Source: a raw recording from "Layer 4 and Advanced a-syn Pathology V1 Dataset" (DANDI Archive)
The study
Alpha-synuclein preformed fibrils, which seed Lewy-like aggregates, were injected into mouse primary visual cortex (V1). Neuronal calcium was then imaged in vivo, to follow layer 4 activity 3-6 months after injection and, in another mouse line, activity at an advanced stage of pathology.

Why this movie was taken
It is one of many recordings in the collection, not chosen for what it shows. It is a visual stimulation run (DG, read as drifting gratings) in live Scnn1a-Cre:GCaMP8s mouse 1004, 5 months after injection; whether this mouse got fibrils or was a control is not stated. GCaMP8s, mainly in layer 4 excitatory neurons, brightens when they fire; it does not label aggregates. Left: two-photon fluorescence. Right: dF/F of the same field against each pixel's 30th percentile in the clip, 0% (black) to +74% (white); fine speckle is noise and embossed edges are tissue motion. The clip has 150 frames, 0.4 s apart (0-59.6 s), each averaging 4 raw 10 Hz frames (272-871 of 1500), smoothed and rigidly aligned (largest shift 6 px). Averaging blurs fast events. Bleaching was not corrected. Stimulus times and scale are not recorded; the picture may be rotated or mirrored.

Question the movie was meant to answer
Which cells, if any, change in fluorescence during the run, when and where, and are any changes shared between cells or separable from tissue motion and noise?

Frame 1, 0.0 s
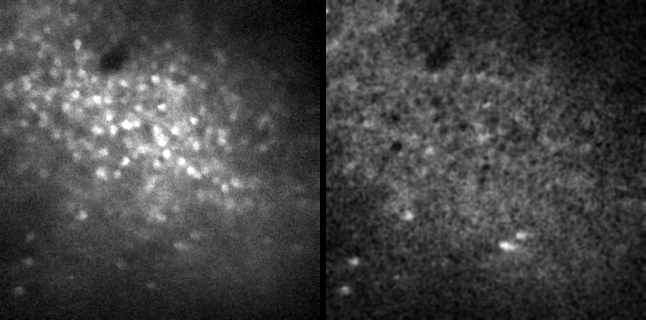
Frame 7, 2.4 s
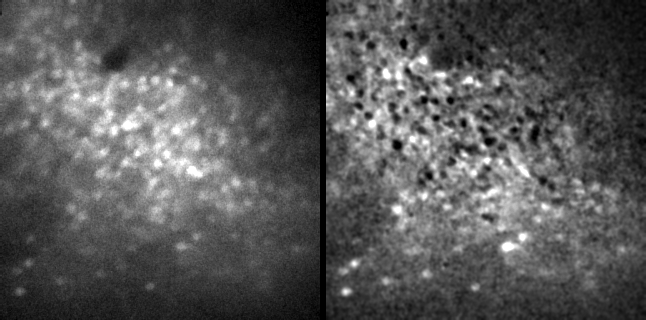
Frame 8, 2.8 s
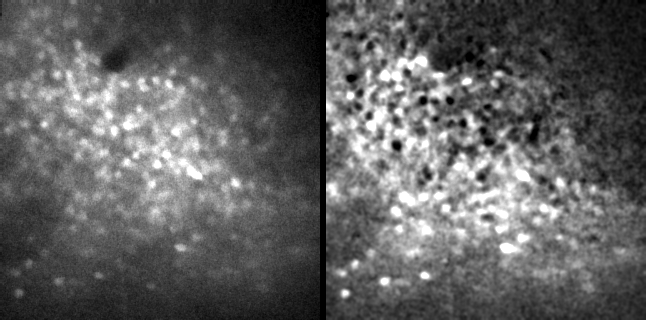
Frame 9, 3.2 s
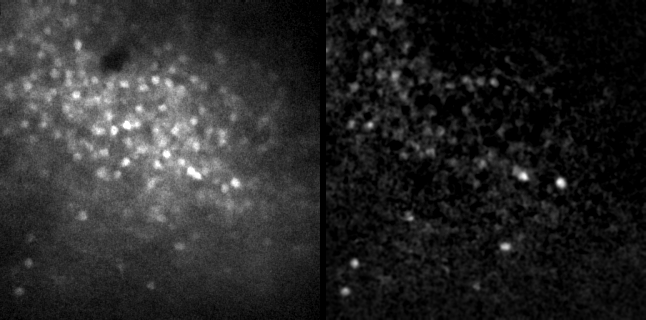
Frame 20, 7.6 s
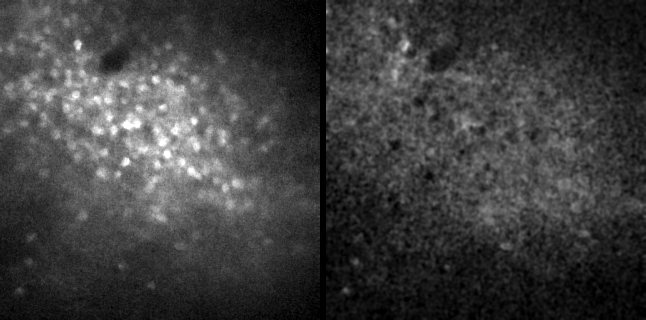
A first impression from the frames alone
Activity may repeat as one 32 s cycle (eight 4 s slots), which would reduce the similarity lags of 12, 20, 32 and 44 s to a single internal lag. Seen: several states recur about 32 s apart. Five cells brighten at both 22.0 and 54.0 s. The lower-edge pair is active at 20.4-22.4 and again at 52.4-54.4 s. The soma beside the vessel is bright near 8.0-8.4 and 40.4-40.8 s. Neuropil is raised at 0.0 and 32.0 s and around 8 and 40 s, and nearly absent at 4.8/37.2, 6.8/38.8, 10.0/42.4 and 22.4/54.4 s. Clear exceptions exist: the strong rises at 15.6 and 18.8 s have no equal near 47.6 and 50.8 s. Arithmetic: in a 32 s cycle, lags of 12 and 20 s are the same circular lag (12 + 20 = 32), and 44 = 32 + 12. Four similarity peaks therefore need only a 32 s sequence plus two resembling slots three steps apart. Inference: eight gratings in fixed order would produce this, with the two slots perhaps sharing orientation. The clip holds fewer than two cycles and the pairs were picked by eye.

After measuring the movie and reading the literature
Four-second pulses seen; 32-second cycle not shown
Activity in this mouse's visual cortex pulses about every 4 seconds, as it does in four other grating recordings, and several cells do become active again 32 seconds later, but only 21 of 193 cells favour that spacing, about what chance gives, so a repeating 32-second sequence is possible but not shown.

The finding proposes that activity in this layer 4 field runs through one 32 s sequence of eight 4 s slots, which would explain similarity at 12, 20, 32 and 44 s. The decisive tests, the full 1500-frame run and the stimulus log, were not available, and the cell count in this clip does not favour the cycle: 21 of 193 cells have their two best slots eight apart, against 18.6 expected.

Several listed recurrences are real. After re-registration, neuropil subtraction and removal of eight motion frames, the soma beside the vessel fires near 8 and 40 s, and one of the touching pair from about 20 and 52 s. Five cells strong at 22 s return at 54 s. But the other cell of the pair does not repeat at 32 s, the mid-band soma fires in most slots and matches itself best at 44 s, and groups at 15.6 and 18.8 s do not return. In population and neuropil similarity, 44 s exceeds 32 s.

The better-supported part is a 4 s clock. Neuropil pulses at about 4 s significantly in four of five grating runs, with clustered phase relative to the first raw frame (R 0.88, p 0.011). The fifth run gives p 0.07, and the spontaneous run has a weak 4 s component (p 0.034), so that control is imperfect. Trials started with the acquisition are the natural cause, but this is inferred.

Trial order is less certain. Lags of 3, 5, 8 and 11 slots exceed others when grating runs are pooled (p 0.0005) and not in the spontaneous run. The sign is positive in five of five grating runs, but only two are individually significant, and much of it is lag 3. Lag 8 itself is not significant in any of the four other grating runs. Runs agree at the same raw slot (r about 0.15-0.17), but after removing lag effects p is 0.09, and shifts of four or five slots fit almost as well. When runs are predicted from each other, eight slots works (r 0.20) but eleven and fourteen fit better. Eleven slots would also fold 12 s and 32 s into one lag, so the original arithmetic is not unique.

Ordered gratings have been used in V1 imaging (PMC8397766), and eight-direction pseudo-random blocks alongside layer 4 imaging (PMC6971207); grating-driven neuropil is known (PMC5519560). Nothing bears on alpha-synuclein. The excerpt, with at most seven slot pairs at lag eight, is too short. All raw frames should show 32, 64 and 96 s peaks if the idea is right, 44 and 88 s if the cycle has eleven slots, and no regular peak if shuffled.

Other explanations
1. Fixed or seeded shuffle without strict 32 s period: about 30%. For: shared structure, 14-slot model r 0.26, failed recurrences at 15.6 and 18.8 s. Against: absolute alignment not proven (lag-removed p 0.09; shifts of 4-5 slots as good).
2. Per-mouse random order with chance lag peaks: about 25%. For: lag 8 in 0 of 4 other runs, contrast significant in only 2 of 5, cell count at chance. Against: pooled contrast p 0.0005 and spontaneous run opposite.
3. 44 s, 11-slot cycle: about 12%. For: main's top population lag, best held-out fit; it makes 12 and 32 s one circular lag (3 + 8 = 11), so the finder's arithmetic is not unique. Against: odd number of slots, 16 same-position pairs.
4. Spontaneous activity, arousal, slow filtering, motion or focus: about 8% together for the lag pattern. For: the spontaneous run has a weak 4 s component; similarity with the median image falls slightly after 33 s. Against: the spontaneous run has no 4 s teeth in population similarity, and frames with motion were removed.
The eight-slot cycle holds the remaining 25%. An alpha-synuclein effect cannot be tested: injection status unknown.

Data handling. Averaging 4 raw frames gives a 0.4 s step, so one slot is exactly 10 frames; a faster rhythm (respiration, heartbeat) aliased to 4 s is not excluded by these files but would not be expected to share phase across mice (inference). The 60 s excerpt gives at most 7 slot pairs at lag 8, the main limit. Gaussian detrending alone lifts lag 3 in the spontaneous run (z up to 1.7) but not in the response measure of a check (z -0.25 to -0.97). Single-plane imaging: no projection.

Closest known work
Nearest: PMC8397766 (passages opened), mouse V1 two-photon imaging with 12 grating directions shown IN ORDER, 2 s on and 4 s grey, eight repeats, so a fixed sequence repeats. Same: fixed-order gratings in V1. Different: 72 s cycle (computed), known stimulus, Emx1 line, no alpha-synuclein. Left as new: only the attempt to infer an unstored order from activity, which is not conclusive.
PMC6971207 (passages opened): Scnn1a-Cre layer 4 imaging plus eight-direction gratings in pseudo-random blocks, 3 s on and 5 s grey. It shows that eight directions need not mean a fixed cycle (rivals 1 and 2).
PMC5519560 (passages opened): neuropil follows gratings more reliably than somata. Same: stimulus-linked neuropil. Different: layer 2/3, two directions.
PMC8643497 (only reference-list matches read): cortical imaging after striatal fibrils; different question.

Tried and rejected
- Frame-lag prominence after subtracting each cell's mean phase response: the 4 s dips are made by the subtraction; per-lag results not used.
- Whole-slot mean patterns: slow drift dominates; the spontaneous run gives spurious peaks at lags 1 and 7.
- Slot-permutation z after detrending: biased at lags 3-4, up to +2.4 in the spontaneous run. It gave the strongest apparent support (lag 3 and 8 pooled p 0.001) and is not relied on.
- Pairwise between-run matrices depend on the response window: with some windows several pairs are near zero or negative; three windows were averaged in checks.
- Shared absolute order by shift control: not established.
- Matching cells to the same mouse's other DG run: no common field (0.077).
- First pipeline run failed on a library argument.

